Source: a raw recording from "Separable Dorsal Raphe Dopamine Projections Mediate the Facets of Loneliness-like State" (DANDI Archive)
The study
The authors image central amygdala neurons in freely moving DAT-Cre mice whose dorsal raphe dopamine neurons express red-light-gated ChrimsonR or control tdTomato. Mice explore a three-chamber arena for 5 min, then for 10 min with an unfamiliar juvenile mouse under one cup and a new object under another. Sessions are run group-housed, with or without red light on the dopamine axons in the amygdala, and after 24 h of isolation.

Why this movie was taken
One recording of many, not chosen for its content. Male C408 (ChrimsonR, subordinate rank, P129), group-housed, stimulation session. One-photon miniature microscope through a GRIN lens; neurons express GCaMP7f (brighter when active). Left: spatially band-pass filtered, motion-corrected fluorescence. Right: same field, each pixel minus its 25th percentile in this clip. An outer ring is the lens rim and may flicker with motion; dark halos round active cells come from the filter. 200 frames, 6 raw frames averaged in each, about 0.3 s apart, 0 to 59.7 s, starting 6.9 min into a 16 min recording, by protocol with juvenile and object present. Approach and light-pulse times are not given; behaviour is not shown; scale not recorded; contrast fixed.

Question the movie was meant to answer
How do dopamine input and social isolation affect the way central amygdala neurons represent social and non-social stimuli?

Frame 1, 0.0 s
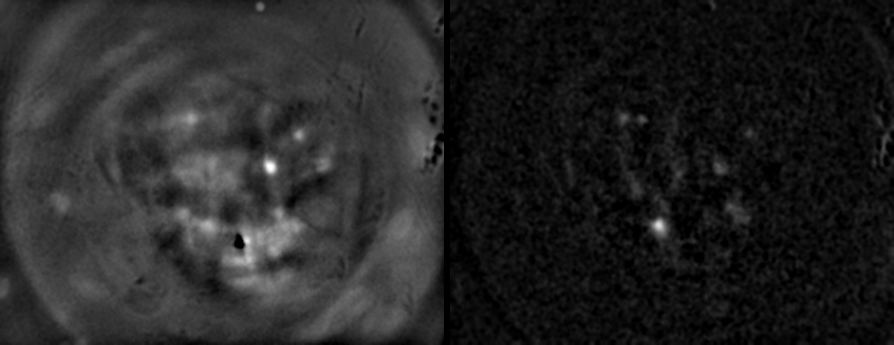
The central amygdala is a mostly GABAergic nucleus whose neurons inhibit one another locally (PMC12240933) and project to brainstem, hypothalamus and extended amygdala, shaping defensive, appetitive and social responses. When a neuron here fires a burst, calcium enters through voltage-gated channels and binds GCaMP7f, so its soma brightens within a fraction of a second and fades over roughly a second or more; single spikes may go unseen. Dorsal raphe dopamine axons end among these cells; in other work these neurons respond to social contact after isolation, and light on their terminals in amygdala slices evoked fast glutamate currents in most cells tested (PMC4752823). In this mouse they carry ChrimsonR, so red light can release dopamine and probably glutamate while a juvenile and an object are available. The experiment asks whether that input changes which cells respond to each.

At this moment activity is sparse. One neuron stands far above its own baseline, so it is probably firing a burst or has just done so, while a handful of others, including a close pair, are slightly raised and most of the field is at baseline. The brightest soma in the filtered view is raised by less than half as much as the leader, so most of its brightness reflects strong expression or steady calcium. Neither light nor social contact can be inferred from this frame.

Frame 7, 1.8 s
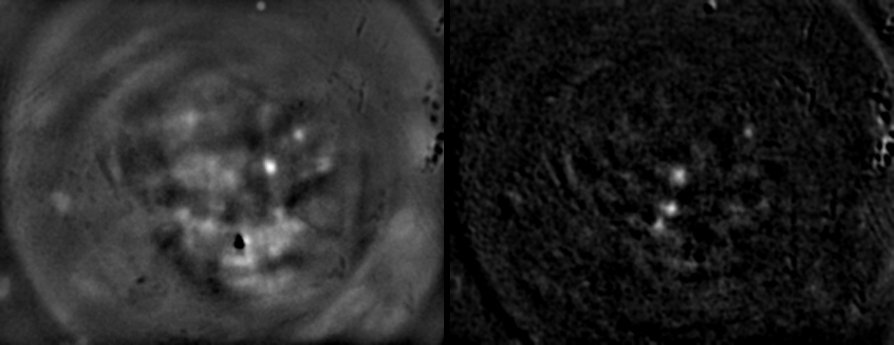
Activity passes from one neuron to its neighbours within about 2 s. The leading neuron climbs until 0.3 to 0.6 s, then dims steadily and by 1.8 s keeps about a third of its peak. That fits a burst that ended, with calcium being pumped out and leaving GCaMP7f; the decay alone does not show that the cell was inhibited.

As it fades, a close neighbour emerges at about 1.2 s and keeps rising, while a third, more central cell, weakly raised since the start, brightens clearly at 1.5 s. All three are visible together, so these are separate cells rather than one shifting. The lens rim moves from 1.5 s, but the motion-corrected tissue hardly shifts, so the third cell's jump is probably real firing. The earlier close pair has sunk to baseline, and the steadily bright soma is losing the small rise it began with.

Staggered inputs or release from local inhibition could each produce this order. A field-wide response to dopamine input is not evident.

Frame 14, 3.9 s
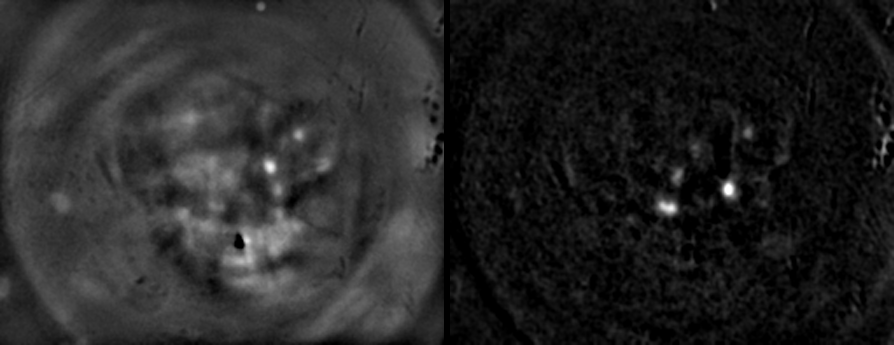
A different neuron now takes over as the most active. It is at baseline at 2.4 s, clearly raised at 3.0 s and still climbing at 3.9 s. A rise sustained for about a second suggests repeated spiking rather than one brief burst, since GCaMP7f would otherwise begin to fade. A faint line running from its soma may be a dendrite, though a shifted edge could look the same.

The dark strip beside this line is the steadily bright soma and an elongated process above it. That soma has been dimming since 0 s, well before this neuron fired, so neither inhibition by the new leader nor its filter halo can have started the decline. Slowing of the soma's own spiking is the simplest reading, but a slight change of focus as the lens moves remains possible.

The first leader decays to near baseline, and the central cell fades more slowly. The close neighbour instead stays active and gains a second lobe by 2.1 s, probably an adjoining soma recruited within a second.

Activity thus moves between small groups while most cells stay quiet, which argues against a uniform dopamine-driven excitation but does not exclude a cell-specific effect.

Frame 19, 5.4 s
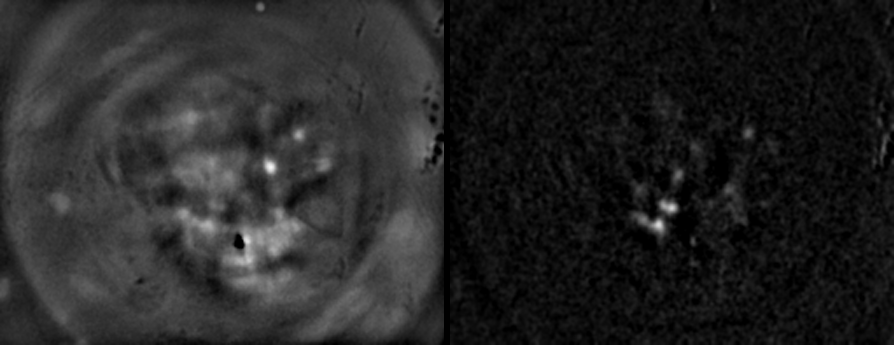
The neuron that led at the start fires again, returning activity to the neighbourhood of the active pair. It goes from baseline to clearly bright within one 0.3 s step at 5.4 s, together with an elongated arm beside it that could be a second neuron or a proximal dendrite. The abrupt joint onset fits a shared input. So the network reuses the same cell within seconds, rather than moving only to new ones.

The leader at 3.9 s stops climbing and falls steadily to a faint remnant by 5.4 s, as expected when a burst ends and calcium is cleared. The pair holds bright until 5.1 s, longer than a single burst would probably last, so it is probably still spiking. Its two lobes change in relative strength, which supports two adjoining somata.

The line I called a possible dendrite vanishes by 4.2 s, just as its soma stops climbing. A thin branch would clear its calcium first, so a dendrite stays possible, but a shifted edge cannot be excluded. The steadily bright soma stays low after the leader has faded, which again separates its decline from that cell's halo.

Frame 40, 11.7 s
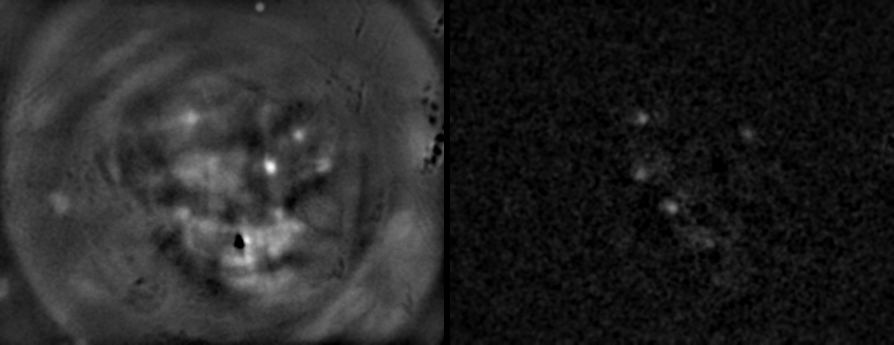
The reactivated first leader fires strongly, while the neighbouring pair keeps up a slower, sustained activity. The leader climbs to a peak at about 6.3 s, so it probably spikes for about a second; it has lost half of that by 7.5 s, is a faint remnant at 8.4 s and is near baseline by 9.6 s as calcium is cleared. The arm beside it peaks earlier, at 5.7 s, and fades while this soma is brightest, so it is probably a briefly active second cell rather than a dendrite.

The pair looks weaker at 6.3 to 6.6 s but recovers within a second; the bright neighbour's filter halo could explain this without inhibition. The pair then fades to mainly one lobe. Signal lasting some 10 s implies repeated spiking, probably under continuing excitatory drive. A small cell nearer the steadily bright soma gives one brief burst, peaking at 7.8 s.

By 11.7 s, two cells at baseline at 10.8 s rise weakly elsewhere, so activity is spreading. The steadily bright soma passes its lowest level near 9.6 s and has barely begun to recover, long after its neighbours' bursts ended, so a slow fall in its own firing or a focus change fits better than inhibition by one of them.

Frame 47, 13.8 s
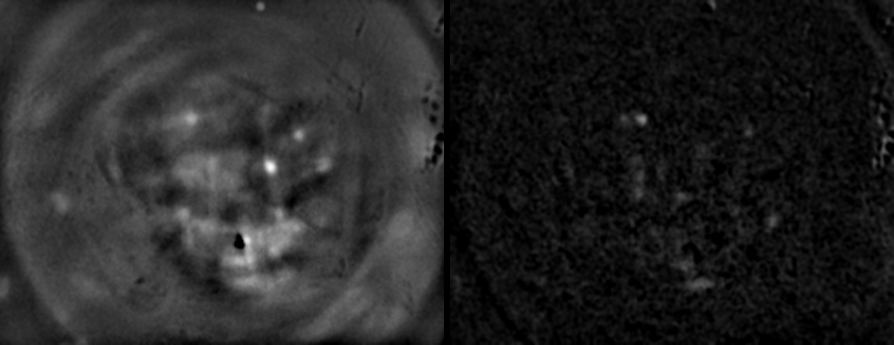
Two previously weak neurons now fire strong, nearly coincident bursts. Both brighten at 12.0 s, so the weak rises noted at 11.7 s were real onsets. The one nearer the pair peaks at 12.3 s and keeps about a fifth of that by 13.5 s. The other, in the upper field, dips at 12.3 s, then climbs to a peak at 12.9 s, probably a brief volley followed by a stronger burst. A shared input with different gain or delay could explain this, as could chance overlap; the dip alone does not show inhibition.

The pair's long activity ends as its remaining lobe fades by 13.2 s, so its excitatory drive has probably stopped. A cell beside it is active only briefly, from 12.3 to 12.6 s. At 13.2 s a compact distant cell and an elongated patch appear, both weaker by 13.8 s. The distant cell's sharp rise and smooth fade look like a short volley; the patch may be out-of-focus tissue rather than a soma.

The lens rim flickers only at 13.8 s, after all these onsets, and the tissue itself barely shifts, so movement is unlikely to have produced them. Activity remains confined to a few cells.

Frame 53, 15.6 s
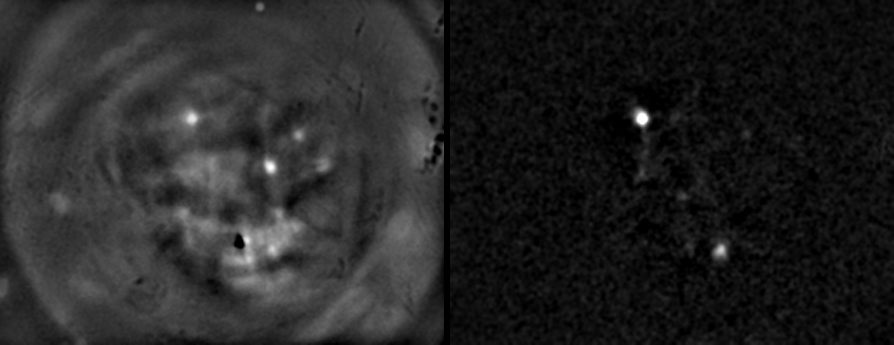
Two widely separated neurons fire strong bursts about a second apart, after activity has sunk to weak remnants at 14.4 s. The first, low in the field, goes from weakly raised to bright by 14.7 s, stays bright at 15.0 s, then dims. A thin, forked line leads away from its soma at 14.7 and 15.0 s and is nearly gone by 15.3 s. With the tissue almost still, this is probably a dendrite: spikes can spread back into dendrites, and thin branches clear calcium faster than the soma.

The second is the upper neuron that burst at 12.9 s. Its signal holds weak until 15.0 s, rises at 15.3 s and surges at 15.6 s, so it is driven again within about 3 s. The spot below it that brightens from 15.0 to 15.3 s lies where the other 12 s neuron fired, so that cell probably gives a small volley too. A line runs down from the upper soma at its surge, probably its own dendrite, though a fainter streak lay there at 13.8 s.

The patch and distant cell noted at 13.2 s fade smoothly and are gone by 14.4 s, as brief calcium signals would. The staggered onsets give no sign of a common trigger.

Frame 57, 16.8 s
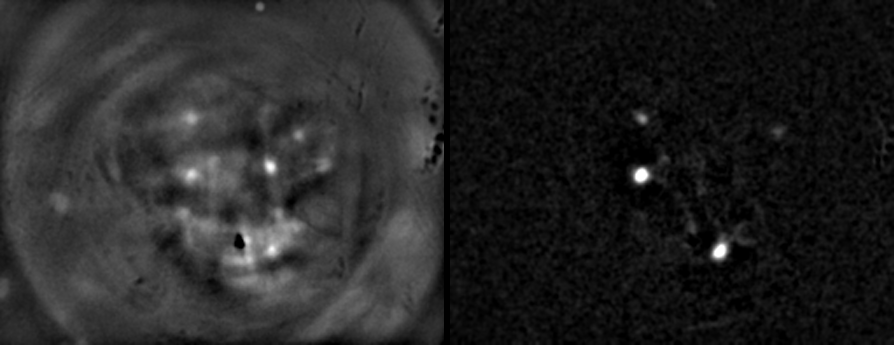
Firing now overlaps in two neurons while a third falls quiet. The neuron below the upper one, which burst at 12.3 s, follows its small volley at 15.0 to 15.3 s with a strong burst: it is clear at 15.9 s, bright by 16.2 s and still at its peak at 16.8 s.

The neuron that led at 14.7 s begins to climb again at 15.9 s and jumps to a new peak at 16.5 s, before its calcium has cleared, so it has resumed spiking. As it jumps, the fine forked line returns in the same layout as at 14.7 s, which strengthens the dendrite reading: spikes probably carry calcium back into the same branches. Other fine lines lie beside the neuron firing below the upper one and are probably its own processes, so they do not need tissue movement.

The line from the upper neuron is almost gone at 15.9 s, when its soma has stopped climbing, as a fast-clearing dendrite would be. Its soma fades from 16.2 s, consistent with calcium clearance. Shared excitation could explain the overlapping rises, but chance could too. Other cells change little.

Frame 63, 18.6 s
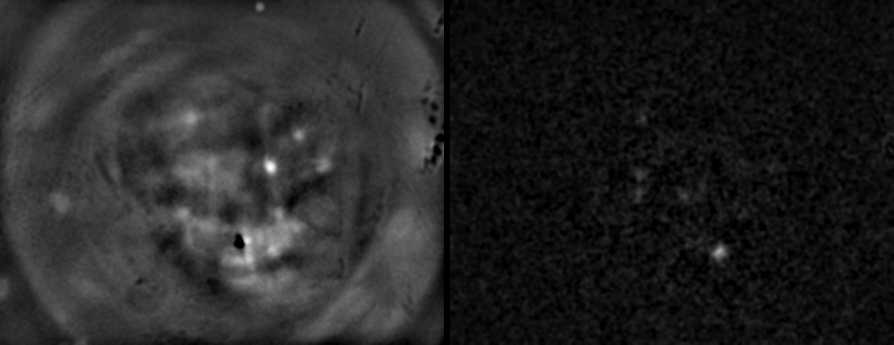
The local network goes quiet as both bursts wind down, with no new strong firing replacing them. The cell below the upper neuron is at its peak at 16.8 s, falls to half within about 0.7 s and is almost at baseline by 18.6 s, as calcium clearance after a burst would give. The 14.7 s leader peaks slightly earlier, at 16.5 s, yet takes about 1.6 s to halve and keeps a weak remnant. That slower fall suggests that it goes on spiking at a decreasing rate rather than stopping at once. Neither decay requires inhibition.

A small spot beside the leader rises at 17.4 to 17.7 s, while the leader is already falling, and fades by 18.6 s. It is probably a weakly active neighbouring cell, since a backpropagating signal should rise with the soma.

The leader's fine lines vanish by 17.1 s, once its soma has begun to dim. Thin branches losing calcium before the larger soma would do this, so it agrees with a dendrite. Faint spots at 18.6 s are too weak to call firing.

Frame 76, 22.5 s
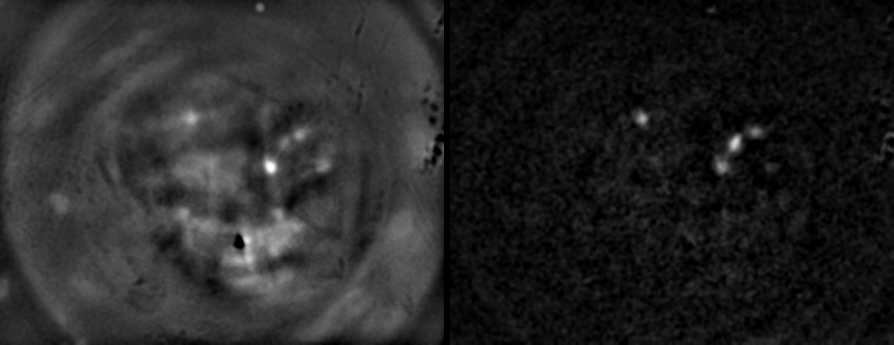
The network passes through a lull broken by one burst, then re-engages in two separate places. The 14.7 s leader fades to baseline by 20.4 s, a slow tail. During it, a neuron on the flank of the steadily bright soma fires a clear burst: it rises at 18.9 s, peaks at 19.5 s and halves in about 0.6 s, a single volley followed by calcium clearance.

The steadily bright soma itself climbs gradually from about 19 s to the end of this interval. Its calcium is therefore not fixed; it probably raises a tonic firing rate over seconds, although a focus change could contribute.

The upper neuron, at baseline at 21.3 s, fires its next burst: it is bright at 21.6 s, peaks at 21.9 s and has lost half by 22.5 s. At 22.5 s two cells join the bright soma in a short chain, the middle one from baseline within 0.6 s.

This clustered onset could reflect shared excitatory input, local disinhibition or chance. The rim flickers but the tissue barely shifts, and both cells are compact, so they are probably firing. Most cells stay silent, so no field-wide response to dopamine input is evident.

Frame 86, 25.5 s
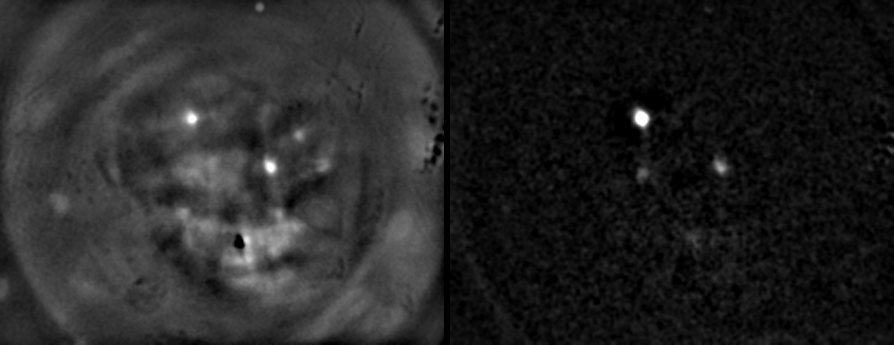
The upper neuron ends one burst and starts a longer, stronger one, while the chain of neighbours fires in turn and then goes quiet. Its calcium clears almost to baseline by 23.4 s, yet its soma is very bright by 24.0 s, climbs until about 24.9 s to twice the height of the earlier burst, and holds there at 25.5 s. A rise and hold lasting about 1.5 s needs renewed, sustained spiking, probably under stronger excitatory drive.

In the chain, the middle cell peaks at 22.5 s and fades as the outer cell brightens to its peak at 23.1 s; the outer cell is almost gone by 24.6 s. Its smooth rise and fall in still tissue look like real firing. The steadily bright soma levels off at a raised level, probably through continued spiking.

The faint streak below the upper neuron returns with this burst in the place seen at 15.6 s, so it is probably that cell's dendrite. The spot beyond it, at 23.4 s and again at 25.5 s, is the neuron that burst at 12.3 and 16.8 s, now firing weakly on its own schedule.

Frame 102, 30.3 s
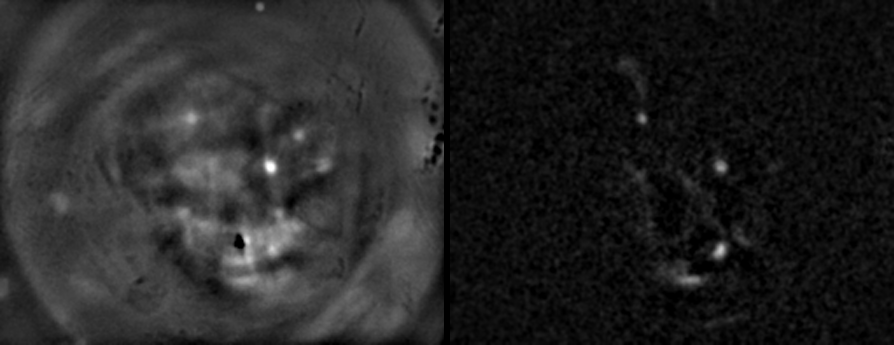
The upper neuron keeps firing for nearly 5 s and then stops, while the cell below it fires one short, strong burst within that period. The upper soma stays near its maximum from 24.9 to 28.5 s, apart from a brief dip of about a quarter at 26.4 s, so spiking continued under steady drive with one short pause. It falls from 28.8 s, is at half by 29.4 s and a small remnant by 30.3 s, as expected when spiking ends and calcium is cleared.

The lower cell stays weakly raised until 27.0 s, peaks at 27.9 s, fades at 28.8 s and is gone by 30.3 s. Its burst during the upper cell's firing shows no sign of strong suppression between them; shared input or chance could explain the overlap. The steadily bright soma stays modestly raised.

At 30.0 to 30.3 s the neuron that led at 14.7 s fires again, low in the field. One of the faint streaks reaching it follows the path of its earlier forked line, so it is probably the same dendrite filling. A flat patch below brightens with it, where the 13.2 s patch appeared.

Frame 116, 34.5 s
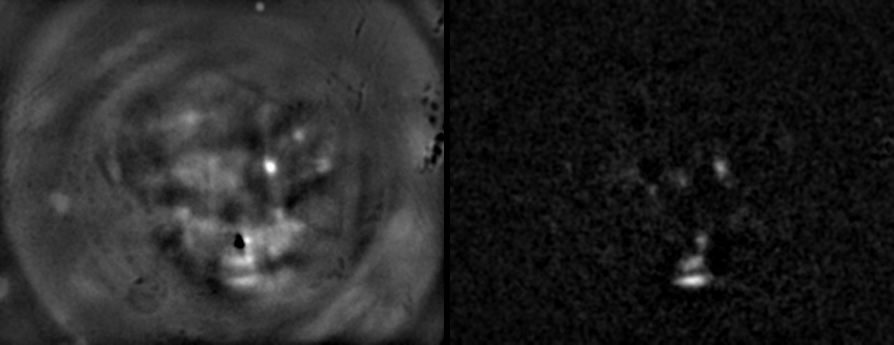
Three neurons fire brief, nearly coincident bursts, and then most of the local network falls quiet before activity rises low in the field. The 14.7 s leader, raised again at 30.3 s, dims by 30.9 s and is a faint trace by 31.8 s. As it fades, a neuron beside it and the cell below the upper neuron are very bright at 30.9 s. Both dim by 31.8 s and approach baseline by about 33 s, as expected after short bursts. Shared input could explain the clustering, but chance could too. The streak leaving the new low neuron appears at its onset and is probably a dendrite.

The steadily bright soma stays modestly raised throughout, which fits continued spiking.

The flat patch, raised since 30.3 s, jumps between 33.0 and 33.6 s and then starts a slow decline. Two lobes above it follow, one peaking at 34.2 s at the place of the small spot seen at 17.7 s, the other at 34.5 s. The tissue hardly shifts during these staggered rises, so several cells were probably recruited, the patch perhaps being an out-of-focus one. Its banded shape and a change of depth keep this uncertain.

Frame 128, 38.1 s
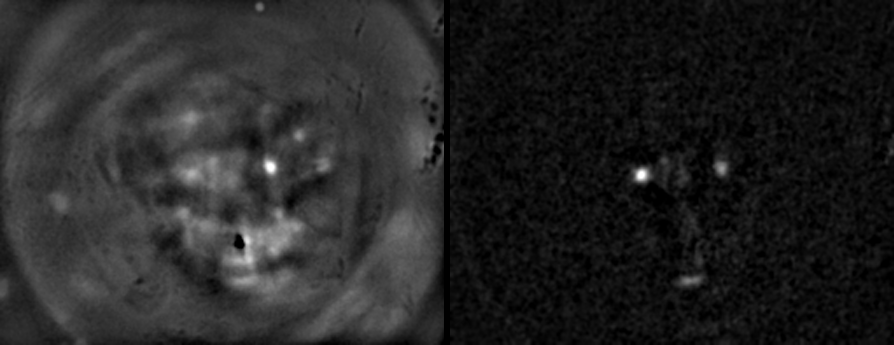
The network stays mostly silent for about 3 s, then the neuron below the upper cell fires again. It is near baseline at 37.5 s, rising at 37.8 s and among the brightest cells by 38.1 s, a strong burst in a cell that had already fired at 12.3, 16.8, 27.9 and 30.9 s. It therefore seems to receive repeated drive. Faint streaks beside it at 38.1 s lie where its lines appeared in earlier bursts, so they are probably its dendrites; the dark strip is probably its filter halo. No other neuron joins it strongly, so this looks like cell-specific drive.

Low in the field, the two lobes fade over about 2 s, while the flat patch dims gradually, taking about 3 s to halve, and is still raised at 38.1 s. Such a smooth decline in still tissue fits an active cell, perhaps out of focus, spiking at a falling rate. A slow return to the original depth of focus remains possible.

The steadily bright soma remains modestly raised, consistent with continued spiking.

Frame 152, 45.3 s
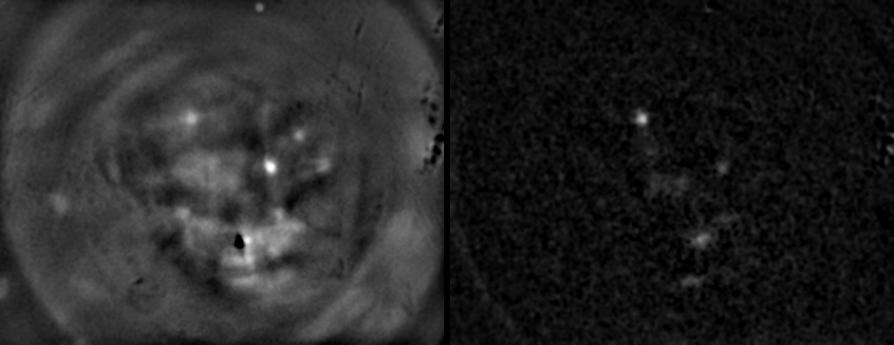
The neuron that fired at 38.1 s bursts again before activity passes to others. Its soma dims by 39.3 s, rises to a second peak at 40.5 s and is near baseline by 42.9 s as calcium is cleared. The low neuron that led at 14.7 s fires from 40.8 s, peaks at 41.1 s and fades over the next 2 s; its forked line returns, so it is almost certainly a dendrite.

A close neighbour of the first cell then fires, peaking at 42.6 to 42.9 s, followed by the central cell at 43.2 s and, more weakly, the flank neuron that burst at 19.5 s. The neighbour fades while the central cell persists, then both subside as the upper neuron fires, peaking at 44.7 s and already decaying at 45.3 s. Staggered inputs or local disinhibition could produce this sequence. The signal low in the field at 45.3 s lies where a small cell fired at 17.7 and 34.2 s, so it is probably that cell.

The steadily bright soma weakens from about 43 s, so its spiking has probably slowed. The flat patch barely declines after 39.3 s and even rises slightly near 43.5 s, which fits ongoing activity better than clearance alone.

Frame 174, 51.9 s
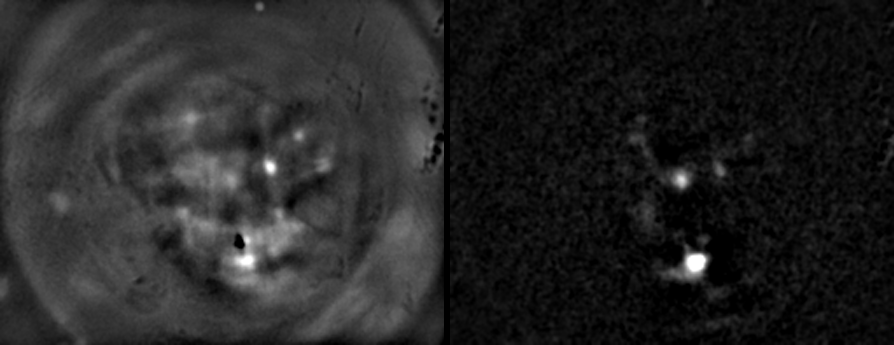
The network falls almost silent, then one neuron fires twice before a larger group becomes active. The upper neuron fades to a trace by 46.5 s. The steadily bright soma sinks to a low point at 47.4 s, supporting slowed spiking, yet stays above its level at 3 to 12 s. The small low cell active at 45.3 s peaks by 45.6 s and is gone by 46.5 s; the flat patch is nearly lost by 47.4 s.

The neuron below the upper cell bursts at 48.0 s, falls back, and bursts more strongly at 49.2 to 49.5 s before its calcium clears by 51.9 s. Fine lines beside it return with these bursts, as its dendrites would. Between the two, at 48.9 s, the small low cell fires again, so this is not drive to one cell alone.

From about 51.6 s, a low neuron and the central one brighten strongly from baseline, and the steadily bright soma rises again. Shared excitation or local disinhibition could recruit them together. The low cell's side extension could be a dendrite or neighbour. Dark surroundings probably come from filter halos rather than inhibition. Dopamine involvement remains untestable without pulse times.

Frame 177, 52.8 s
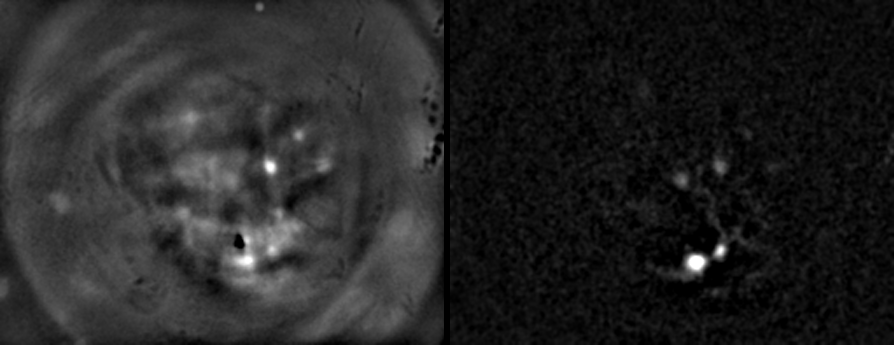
The neuron that led at 14.7 s fires abruptly beside the low neuron, while the group recruited by 51.9 s separates into different time courses. Its soma is only a hint at 52.5 s and clearly bright at 52.8 s, which fits a burst starting within about 0.3 s. It emerges inside its neighbour's dark filter halo, so its rise may be underestimated, and that darkness need not mean inhibition. Fine lines that fork and converge on this soma appear with it, in the layout seen with its bursts at 14.7, 16.5 and 41.1 s. Such repetition, in almost still tissue, makes them very probably its dendrites filling with calcium, most likely from backpropagating spikes.

The low neuron peaks at about 52.2 s and is already declining slowly by 52.8 s, much more slowly than calcium clears from other cells here, so it is probably still spiking at a falling rate. Its side extension dims meanwhile, so it could be a separate cell or a faster-clearing dendrite. The central neuron fades steadily as its calcium clears, and the steadily bright soma stays modestly raised. The shared recruitment I suggested therefore did not produce a shared duration.

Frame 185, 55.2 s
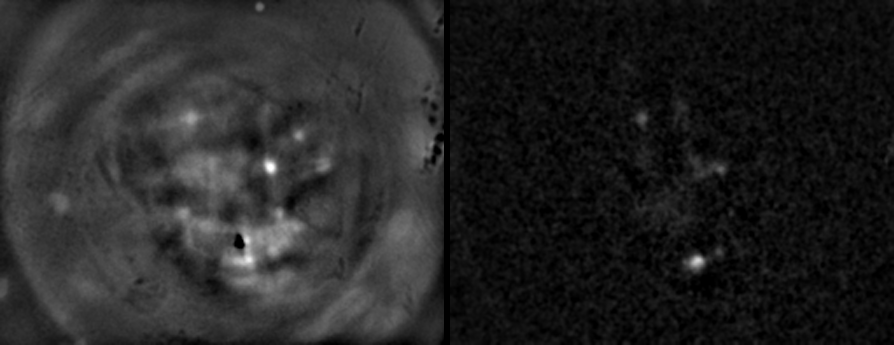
The two adjoining low neurons wind down, the smaller one faster. The 14.7 s leader peaks near 53.1 s, halves in about 1 s and is a trace by 55.2 s, as expected for a short burst followed by calcium clearance. The larger low neuron, declining since 52.2 s, takes about 2 s to halve and is still raised, so it is probably spiking at a decreasing rate; a larger calcium load could also slow its return. Neither decay requires inhibition.

The fine lines persist at 53.1 s, while the smaller soma peaks, and vanish by 53.7 s as it dims. That is the same order as in its earlier bursts, which fits thin dendrites clearing calcium before the soma.

The central neuron's signal is nearly lost by 54.3 s. At that moment the neuron on the flank of the steadily bright soma fires a modest burst, where it fired at 19.5 and 43.2 s, within a diffuse glow that may be out-of-focus processes. The steadily bright soma stays modestly raised. The upper neuron rises weakly at 55.2 s; another burst needs confirmation.

